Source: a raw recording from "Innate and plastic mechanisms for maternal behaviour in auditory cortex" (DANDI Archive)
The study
Mouse pups away from the nest emit ultrasonic distress calls, and virgin females can come to retrieve them while co-housed with a mother and litter. The authors image calcium in excitatory or inhibitory auditory cortex neurons of female mice during tones, pup calls and tempo-morphed calls, to ask how much call sensitivity is innate and how experience and oxytocin shape it.

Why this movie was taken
It is one of many recordings collected to compare responses before and after co-housing. This C57BL/6 pup-naive virgin is at baseline; later she was co-housed during playback of slowed calls. Here pup calls with changed intervals between syllables were played; the session name includes 71b, listed as a prototypical call, and numbers whose meaning is not explained. Sound times are not stored, so no change can be tied to a sound. In vivo two-photon imaging, one grey panel: a calcium indicator (type not stated) in excitatory neurons, brighter as calcium rises with firing. The excerpt is raw frames 448-681 of 2020, about 0.26 s apart, 0-59.14 s, with a 3-frame (0.8 s) running mean that blurs fast changes, light smoothing and fixed contrast. Motion and bleaching are uncorrected; scale unknown; the view may be rotated or mirrored.

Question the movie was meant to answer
Which excitatory neurons, if any, change in brightness while tempo-morphed pup calls are played to a naive female, and when?

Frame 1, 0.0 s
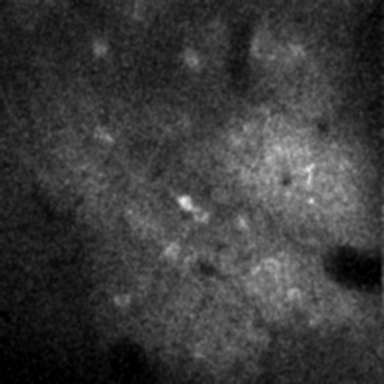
This is a patch of auditory cortex in an awake-or-anaesthetised (state not given) pup-naive virgin female, where excitatory neurons carry a calcium indicator. When such a neuron fires, calcium enters through voltage-gated channels within milliseconds and is cleared over hundreds of milliseconds or longer, so brightness lags and smooths spiking. In other work, excitatory cortical neurons often fire sparsely to sound, while local inhibition, synaptic depression and adaptation shape how they follow syllable rate. Changing the intervals between pup-call syllables therefore probes which tempos this network can signal before maternal experience.

At this moment only a scattering of cell bodies stands out from a diffuse haze of neuropil, the mesh of fine dendrites and axons. The brightest soma touches a dimmer, ring-like neighbour; such rings fit indicator kept out of the nucleus. A short bright process and a nearby spot within the densest neuropil are probably a dendrite segment and another neurite crossing the plane. The large dark gap and smaller dark holes are probably blood vessels, which hold no indicator and shadow tissue beneath. One frame cannot separate recent firing from strong expression or high resting calcium, so the bright soma is only a candidate for activity.

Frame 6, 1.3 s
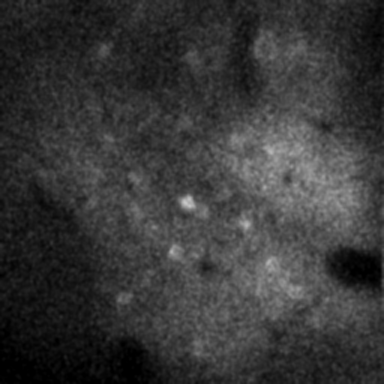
The cortex itself appears to move relative to the imaging plane over this second, so most of the brightness changes probably do not report firing. The thin dendrite-like process and nearby spot vanish from the dense neuropil by about 0.8 s, the upper somata fade, and the ring-shaped neighbour of the brightest neuron loses its dark centre and dims. Small dark vessel profiles change shape or shift at the same time. Calcium clearance could dim a neuron, but it would not reshape vessels. A tilt or depth shift of the tissue explains all of these together, perhaps from a posture change or breathing.

One neuron beyond the ring cell brightens by 0.5–0.8 s, then dims partly by 1.3 s. That time course could fit a small calcium transient, but the same shift could carry its soma through focus. The brightest neuron stays bright throughout, which still cannot separate sustained firing from strong expression. The neuropil shows no clear population-wide surge.

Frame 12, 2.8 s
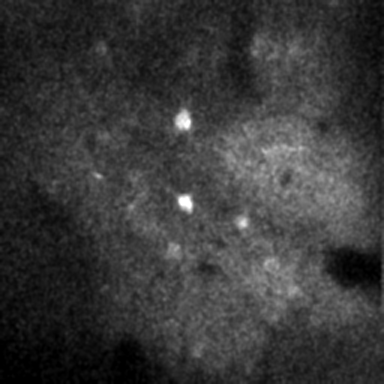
At least one excitatory neuron probably fires here. A cell body barely distinguishable from neuropil at 1.3 s emerges by 2.3 s and is among the brightest by 2.8 s. Such a steep rise fits calcium entry during a spike burst, with the running mean stretching the onset. The previously brightest neuron also climbs, mostly by 2.3 s, then holds near display maximum, so static expression alone no longer explains it. The neuron beyond the ring cell dips around 1.8 s and recovers by 2.6 s.

The tissue is still shifting, though: the ring-shaped neighbour fades, a short neurite appears in the dense neuropil near 2.0 s, at a different place from the process seen at the start, and gives way to a finer neurite, and small vessel profiles change shape. Focus could therefore contribute to every rise, including the new soma's if this depth was not sampled before. Most other somata stay dim and the neuropil does not surge, so any firing looks sparse; whether a call drove it is unknown.

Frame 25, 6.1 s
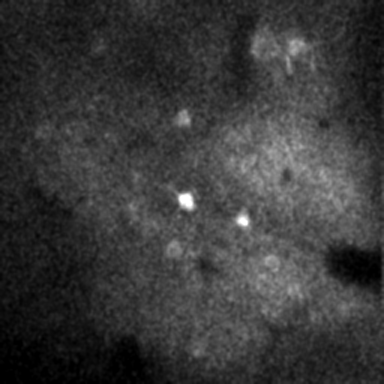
The neuron that emerged by 2.8 s now completes what looks like a calcium transient, which strengthens the firing interpretation. It holds near its peak until about 3.3 s, then fades steadily to a dim soma by 6.1 s. A fast rise and a decay over a few seconds fit a spike burst followed by calcium extrusion and buffering, more than back-and-forth tissue motion.

The neuron beyond the ring cell follows a different course: it dims until about 3.8 s, jumps by 4.6 s and is brighter still at 6.1 s, so it probably fires anew. The brightest neuron dips near 3.8 s, recovers by 4.6 s and is brightest at the end, perhaps from repeated firing. These staggered courses argue against one shared brightness change, although depth shifts can affect cells differently.

Between 5.6 and 6.1 s, a soma across the dark vessel-like band brightens, with thin processes beneath it. Spikes invading dendrites could do this; so could a focus shift. The neuropil shows no surge, so activity still looks sparse and unsynchronised.

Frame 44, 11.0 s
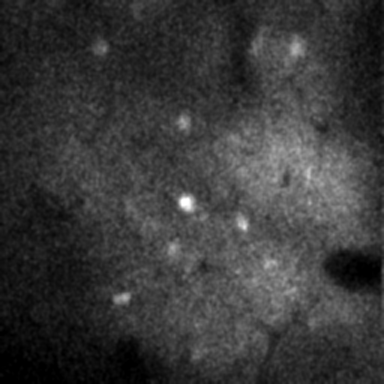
Excitatory neurons still appear to fire sparsely and mostly in turn rather than as a group. The neuron that fired at 2.8 s, which lies between the brightest neuron and the vessel-like band, probably fires again: it has only partly cleared its calcium by 6.9 s, climbs to a new peak near 8.2 s, then fades over about three seconds. A second transient in the same place, with the same asymmetry, fits repeated spike bursts better than a chance focus shift. A more distant soma on the sparse side of the field emerges by 8.7 s and fades slowly, probably a smaller transient. The brightest neuron dips at 7.7 s, recovers by 8.2 s alongside that second transient, saturates the display through 10.2 s, then dims. At 11.0 s another soma, only faint earlier, stands out; one time point cannot separate firing from a focus shift.

The neuron beyond the ring cell fades to near neuropil by 8.7 s and recovers by 10.2 s. The thin processes across the band weaken and return over much the same period, so tissue depth may drive part of both, which weakens my dendritic-spike suggestion. The neuropil shows no surge, giving no sign of a strong population-wide response.

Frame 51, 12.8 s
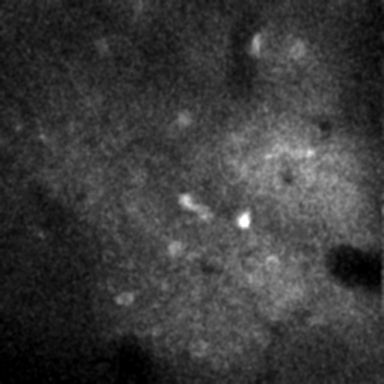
The neuron beyond the ring cell probably fires strongly now. Already moderately bright at 11.0 s, it climbs to display maximum by 11.8 s and stays there through 12.8 s, longer than a brief spike burst would need, so spiking probably continues or calcium is slow to clear. The former brightest neuron instead fades from about 11.8 s, as expected if its firing has eased and calcium is being pumped out. Because the two neurons move in opposite directions, a shared brightness change cannot explain both.

Tissue depth is shifting too. The ring cell regains its dark centre by 11.8 s, then blurs. Around 12.3 s a long neurite appears in the densest neuropil while the short process there fades, and small vessel profiles change. The compact soma near the dim edge becomes a faint ring by 12.3 s, suggesting the plane moved from its cap toward its nucleus, so its earlier prominence may have been focus. The neuropil shows no surge, so activity still looks sparse.

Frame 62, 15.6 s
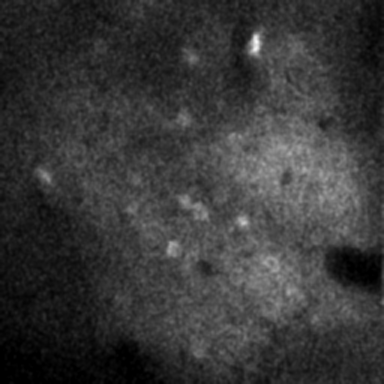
The neuron beyond the ring cell now appears to have eased its firing and to be clearing calcium: it falls from display maximum at 12.8 s, quickly until about 13.8 s, then more slowly. A rise, plateau and tapering decay support the transient suggested earlier. The original brightest neuron keeps fading too.

Other excitatory neurons probably take their turns. An elongated soma on the sparse side of the field emerges at 13.8 s, holds its peak from about 14.3 to 15.1 s and has only begun to fade by 15.6 s. The soma beside the dark vessel-like band dims until about 14.6 s, then jumps to near display maximum by 15.6 s, the steepest candidate onset here, though its decay is still unseen.

Depth drift remains a rival explanation: the ring cell's dark centre sharpens at 13.8 s, the neurite in the dense neuropil disappears, and a small vessel profile lengthens around 14.6 s, then shortens. The soma near the dim edge brightens as its ring closes at 13.3 s and is lost by 15.6 s, so focus probably contributes there. The neuropil still shows no surge.

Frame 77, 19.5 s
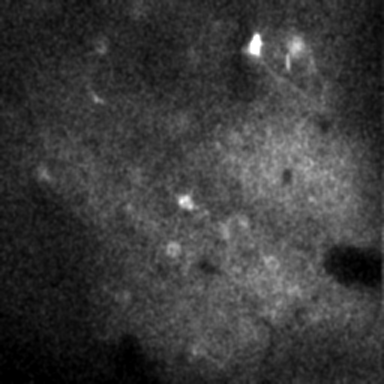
The neuron beside the vessel-like band probably fires again. It peaks near 16.4 s, partly dims through 18.2 s, then climbs back to display maximum by 19.5 s. That fits calcium clearing between two spike bursts, though the decay is incomplete. Its neighbour brightens from 16.9 s with a short process beneath it and stays bright to the end; this could be calcium in a soma and its dendrite, but they could also have come into focus together.

The original brightest neuron, faint through 18.9 s, jumps by 19.5 s, a candidate new onset, while its touching ring neighbour fades. The neuron beyond the ring cell brightens from 17.4 to 18.2 s, then loses it.

Focus is a strong rival at 19.5 s: a long thin neurite appears below the band-side soma, another soma across the band has vanished, and a separate ring cell's dark centre sharpens. The neuropil still shows no surge, so any firing remains sparse and staggered.

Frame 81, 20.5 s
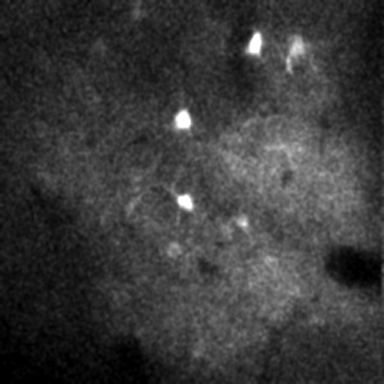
Two excitatory neurons probably fire strongly within about half a second of each other, and both have fired before. The original brightest neuron continues the rise it began by 19.5 s and saturates by about 20.0 s. The neuron that fired near 2.8 and 8.2 s, lying between it and the band-side neuron, is indistinguishable from neuropil at 19.5 s, appears faintly at 19.7 s and saturates by 20.2 s, its third abrupt rise. The running mean would smear an abrupt jump over about three frames, so the true onset could be faster. These two neurons also brightened within a second of each other near 2–3 s and near 8 s. Shared input could recruit both, but a call cannot be implicated.

Thin processes leave the original brightest neuron by 20.2 s. Back-propagating spikes could load its dendrites with calcium, yet the tissue is also changing depth: the long neurite below the band-side soma disappears, others appear in the dense neuropil, and a small vessel profile changes shape. Beyond the ring cell, one soma brightens as the one beside it fades, so focus may contribute. The band-side neuron stays saturated, and the neuropil shows no surge.

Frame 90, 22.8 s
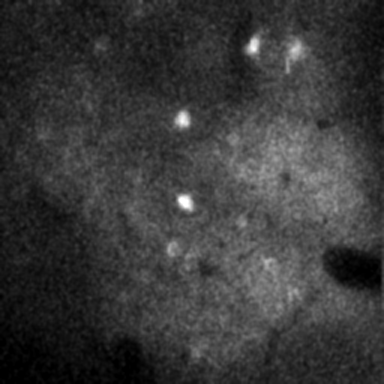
The two excitatory neurons that lit up nearly together now part ways. The soma between the original brightest neuron and the band-side neuron stays at display maximum until about 22 s, then fades steadily through 22.8 s without changing place. With its abrupt onset, this fits a spike burst followed by calcium extrusion, and strengthens the firing interpretation. The original brightest neuron remains saturated, so it may still be firing, or may have begun its decay unseen above the display limit. The band-side neuron also dims from about 22.0 s, but its bright profile narrows, so focus may contribute.

Tissue depth is still changing. The thin processes beside the original brightest neuron and the neurites in the dense neuropil are mostly lost by 21.0 s, too fast and too widespread for calcium clearance alone, which weakens the dendritic-calcium idea. The soma that had brightened beyond the ring cell dims too, while a separate ring cell's dark centre sharpens and a small vessel profile darkens. No new strong onset or neuropil surge appears.

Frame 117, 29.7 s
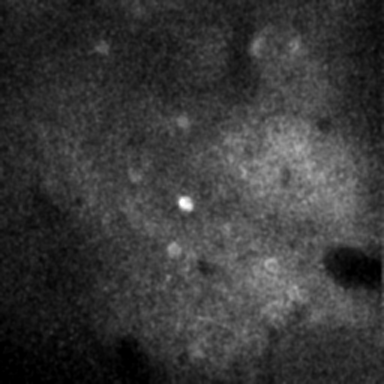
The network is probably in a lull: several excitatory neurons clear calcium over these seven seconds and no new strong transient starts. The soma between the original brightest neuron and the band-side neuron falls fastest by 24.1 s, then tapers to a dim, still recognisable profile at 29.7 s. That long tail fits extrusion slowed by calcium buffering, perhaps with a few residual spikes. The band-side neuron and its neighbour stay fairly bright until about 26 s, then fade to faint, partly ring-like profiles, so easing activity and a focus change may both contribute.

The original brightest neuron is the exception. It has stayed near display maximum since about 20 s and shrinks only slightly at 29.7 s; repeated spiking would explain this better than one burst, though saturation can hide a slow decay.

The neighbour's short process vanishes at 24.1 s, returns by 25.1 s and is lost again by 27.4 s, while a separate ring cell's dark centre fills in. Depth is therefore still shifting. The neuropil shows no surge.

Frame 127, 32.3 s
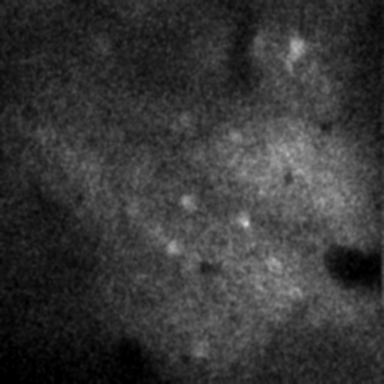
The original brightest neuron is finally clearing its calcium, ending a bright spell of roughly ten seconds. It leaves display maximum after 29.7 s, declines slowly to about half its peak by 31.2 s, then drops more steeply until about 32.0 s, leaving a faint soma by 32.3 s. The gradual part fits spiking that has eased and calcium being extruded; the late drop may include a focus shift.

The lull probably ends as other neurons take over. The band-side neuron's neighbour, faint until about 31.0 s, brightens by 31.5 s as its short process returns, while the band-side neuron itself stays dim. The neuron beyond the ring cell, at the dense neuropil's lower edge, has been lost in neuropil since about 25 s; it reappears faintly at 31.5 s and is clearly bright by 32.3 s, a candidate new onset whose decay is still unseen.

Depth still competes: different neurites come and go in the dense neuropil at 30.2–30.5 s and 31.5–31.7 s, too briefly and locally to show population firing. The neuropil shows no surge.

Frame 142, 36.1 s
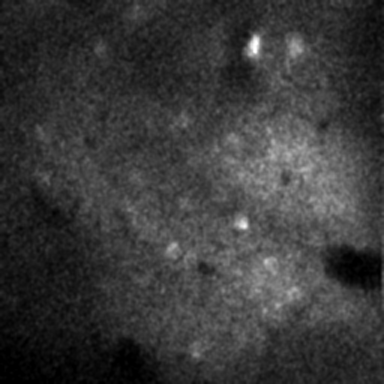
The band-side neuron probably fires again, apparently in two steps. Faint at 32.3 s, it is moderately bright by 33.5 s, holds there through 35.3 s, then jumps to display maximum by 36.1 s. The first step coincides with a change in the adjoining dark vessel-like band, so refocusing may explain it. The later jump fits a spike burst better, because its neighbour dims slightly rather than rising with it and the band changes little; its decay is still unseen.

The neuron at the dense neuropil's lower edge brightens further by 33.5 s, dips near 34 s, peaks near 34.8 s and stays moderately bright, so its rise was not just a flicker. The uneven course could be repeated small bursts or changing focus. The original brightest neuron keeps fading in place, almost into neuropil by 35.3 s, which completes its decay and shows that its long bright spell was not simply fixed strong expression.

The neighbour's short process weakens at 33.5 s, sharpens at 34.8 s and fades again while its soma changes much less, favouring shifting depth over dendritic calcium. The neuropil shows no surge.

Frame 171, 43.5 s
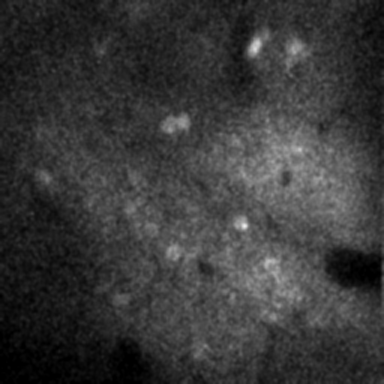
The band-side neuron probably completes one calcium transient and fires again. It fades from 36.1 to 38.7 s, supplying the decay missing earlier, then returns to display maximum by 39.4 s, holds beyond 41.0 s and dims. The lower-edge neuron also dims, jumps by 39.9 s, is brightest around 40–41 s and fades, while the original brightest neuron's ring-shaped neighbour returns beside it and is gone by 43.5 s. Shared input could recruit all three, but the band-side neuron's neighbour nearly vanishes over the same period, so a depth change may contribute.

The neuron that rose abruptly at 20 s then brightens moderately, together with a soma touching it that had not stood out before. The first is faint at 41.0 s, both climb from about 41.2 s and peak near 42.0 s. The band-side neuron's neighbour and its process return only from about 42.0–42.5 s, after the pair is already bright, so that refocusing does not readily explain the pair's rise. The pair then fades by 43.5 s while the neighbour stays in view, which fits calcium clearance. A call cannot be implicated, and the neuropil shows no surge.

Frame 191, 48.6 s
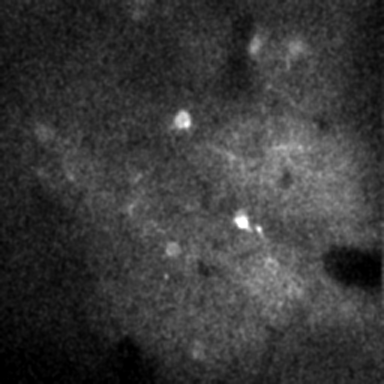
Two excitatory neurons probably fire within about half a second of each other after a quiet spell. The lower-edge neuron continues its fade to near neuropil by 46.1 s, begins to rise by 47.6 s and saturates by 48.1 s. A process and bright spot beside it light up too, possibly spike-loaded dendrite. The touching pair also dims almost to neuropil by 46.9 s, completing a decay; then only the member nearer the dense neuropil, the neuron that rose abruptly at 20 s, brightens from about 48.1 s and is bright by 48.6 s. That selectivity fits firing in one cell better than simple refocusing of the pair. Shared input could recruit both active neurons, but no call can be implicated.

Depth is still a rival: neurites appear in the dense neuropil at 48.6 s, the band-side neighbour's short process returns, and the ring-shaped neighbour of the original brightest neuron changes from irregular to compact at 45.3–46.1 s, then nearly vanishes. The band-side neuron dims slowly, consistent with calcium clearance. The neuropil shows no surge.

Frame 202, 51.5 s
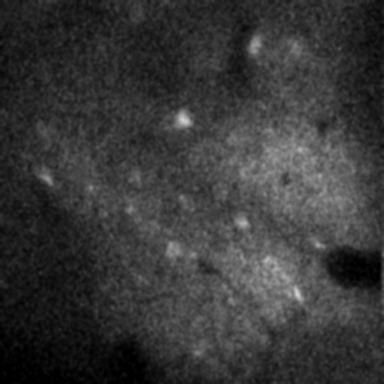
Both neurons that lit up nearly together are now probably clearing calcium, which completes the decays missing earlier and strengthens the firing interpretation. The bright member of the touching pair peaks at 49.2 s, slightly after the lower-edge neuron saturated, then dims gradually through 51.5 s. The lower-edge neuron falls faster, to about half its peak by 50.5 s, and continues to fade. Each soma stays in place, as expected for calcium extrusion after spiking eases.

The process and spot beside the lower-edge neuron nearly disappear by 49.2 s, while its soma is still saturated. Thin dendrites can clear calcium faster than somata, but neurites in the dense neuropil and the band-side neighbour's short process are also lost by 49.7 s, so a depth shift is at least as likely. The original brightest neuron comes faintly back into view at the same time and weakens by 51.5 s, which could be a small transient or that same shift.

By 51.5 s an elongated profile at the sparse edge and short processes near the large vessel gap brighten. Their scattered, late appearance could be firing or refocusing. The neuropil shows no surge.

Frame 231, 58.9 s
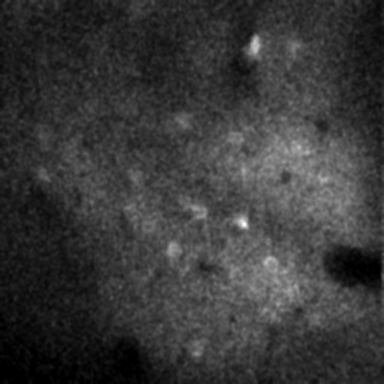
The neuron at the dense neuropil's lower edge probably fires again. It finishes clearing calcium by about 54.0 s, is only faint at 56.3 s, saturates by about 57.0 s and has begun to dim by 58.9 s. A spot beside it and the processes near the large vessel gap are bright at 57.6 s and lost by 58.9 s, so the plane shifted too. Yet at 51.5 s those processes were visible while this soma was only moderately bright, so refocusing alone is a weaker explanation. The bright member of the touching pair keeps fading, a slow tail fitting calcium extrusion.

The band-side neuron dims to a faint rim by 55.3 s, then recovers by 57.6 s as its neighbour fades; firing or depth could explain this. The original brightest neuron reappears as a compact soma around 55.8–56.6 s and fades, and an irregular outline joining it to its ring-shaped neighbour follows by 58.4 s. That exchange between touching cells favours depth. With no neuropil surge, firing still looks sparse, and its relation to calls remains untestable.

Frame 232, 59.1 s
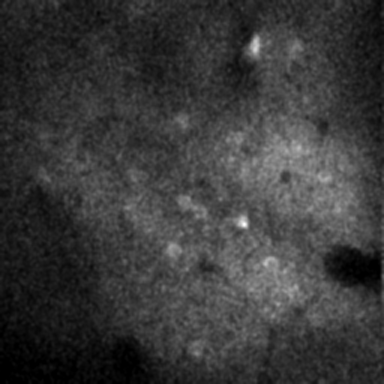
No new firing is evident in this last quarter-second, too short for much calcium to clear. The neuron at the dense neuropil's lower edge stays bright and in place, so its latest transient ends the excerpt with its decay largely unseen. The band-side neuron also holds its brightness.

The tissue probably shifts slightly in depth instead. The irregular outline resolves into the compact soma of the original brightest neuron beside its dimmer ring-shaped neighbour, while the separate ring cell's closed rim opens into an arc. Spiking would change a soma's brightness more than its outline, so these reshaped profiles support the view that focus brings these two touching cells in and out of view.

The neuropil shows no surge. Over the minute, a few excitatory neurons in this naive female probably fired in sparse, staggered bursts, some repeatedly, but without sound times that activity could be spontaneous or call-driven.

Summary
Excitatory neurons admit calcium when they spike, then extrude it over seconds; the indicator reports this slow echo. Across 59 s of naive auditory cortex, a few neurons probably fired in staggered, repeated bursts while most somata stayed dim and the neuropil never surged.

Four neurons carry most of the activity. The neuron between the original brightest and band-side neurons, later seen as the touching-pair member nearer the dense neuropil, rose abruptly near 2.6, 7.5, 20 and 48.5 s and more weakly near 41.5 s, fading after each. The neuron beyond the ring cell, later called the lower-edge neuron, rose near 4.5, 11.5, 17.5, 32, 40, 48 and 57 s. The original brightest neuron stayed bright through most of 2–12 s and again from about 20 to 30 s, then cleared. The band-side neuron brightened near 15.5, 19, 36 and 39 s, and more doubtfully at 57 s. Shifting tissue depth explains many smaller changes, including the exchange between the original brightest neuron and its ring-shaped neighbour.

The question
Partly. The movie shows which neurons change brightness and when, but not whether pup calls caused it, because sound times are missing. Tempo preference cannot be judged either.

The strongest candidate is the neuron between the original brightest and band-side neurons, because it repeats: four steep rises, each followed by a slower decay in place, the largest rising at 19.7–20.2 s and fading from about 22 to 29.7 s. The lower-edge neuron at 11.0–15.6 s and 47.6–51.5 s, and the original brightest neuron from 19 to 36 s, are also good candidates. In other work, somata about 10 µm wide change relatively little when displaced a few microns in depth, while much smaller structures can brighten or dim greatly (PMC7318612); that favours firing for these large somatic changes and refocusing for the flickering neurites, though the size of the shifts here is unknown. The band-side neuron is less certain, since focus shifts accompany several of its changes. Somata that changed outline late in the excerpt are probably focus effects. I cannot exclude weaker responses in dim cells.

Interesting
1. The lower-edge neuron's last four main rises came about 8–9 s apart (near 32, 40, 48 and 57 s). This could follow a repeated stimulus, a slow brain-state rhythm, periodic movement or chance. Confidence is very low: its earlier rises do not keep that spacing, it rises again within the third-minute-mark event near 34.6 s, and the same cell shows no such rhythm in another baseline recording of this field. Autocorrelating its motion-corrected trace over all 2020 frames, then aligning sound logs, would test this.

2. The original brightest neuron twice stayed bright for about 10 s, whereas the other strong transients began to dim within a few seconds. It may have spiked repeatedly, or it may clear calcium slowly. Fixed strong expression is unlikely, because it faded nearly to background by 37 s and was mostly dim in another recording of this field, although focal depth may differ there. Unclipped traces and cell-attached recording would separate these.

3. Neighbours were recruited differently. The touching pair brightened together only near 42 s; at the other four rises of one member its partner stayed dim, so they probably have separate inputs or thresholds. That same member rose or recovered within about a second of the more distant original brightest neuron near 2, 8, 20 and 49 s, more often than expected from randomly shifted timing, although the last was faint. Shared input could link them, but so could a shared depth change, and confidence is low. Volumetric imaging with neuropil subtraction would test both, and aligning sound times over repeated calls would test shared drive.

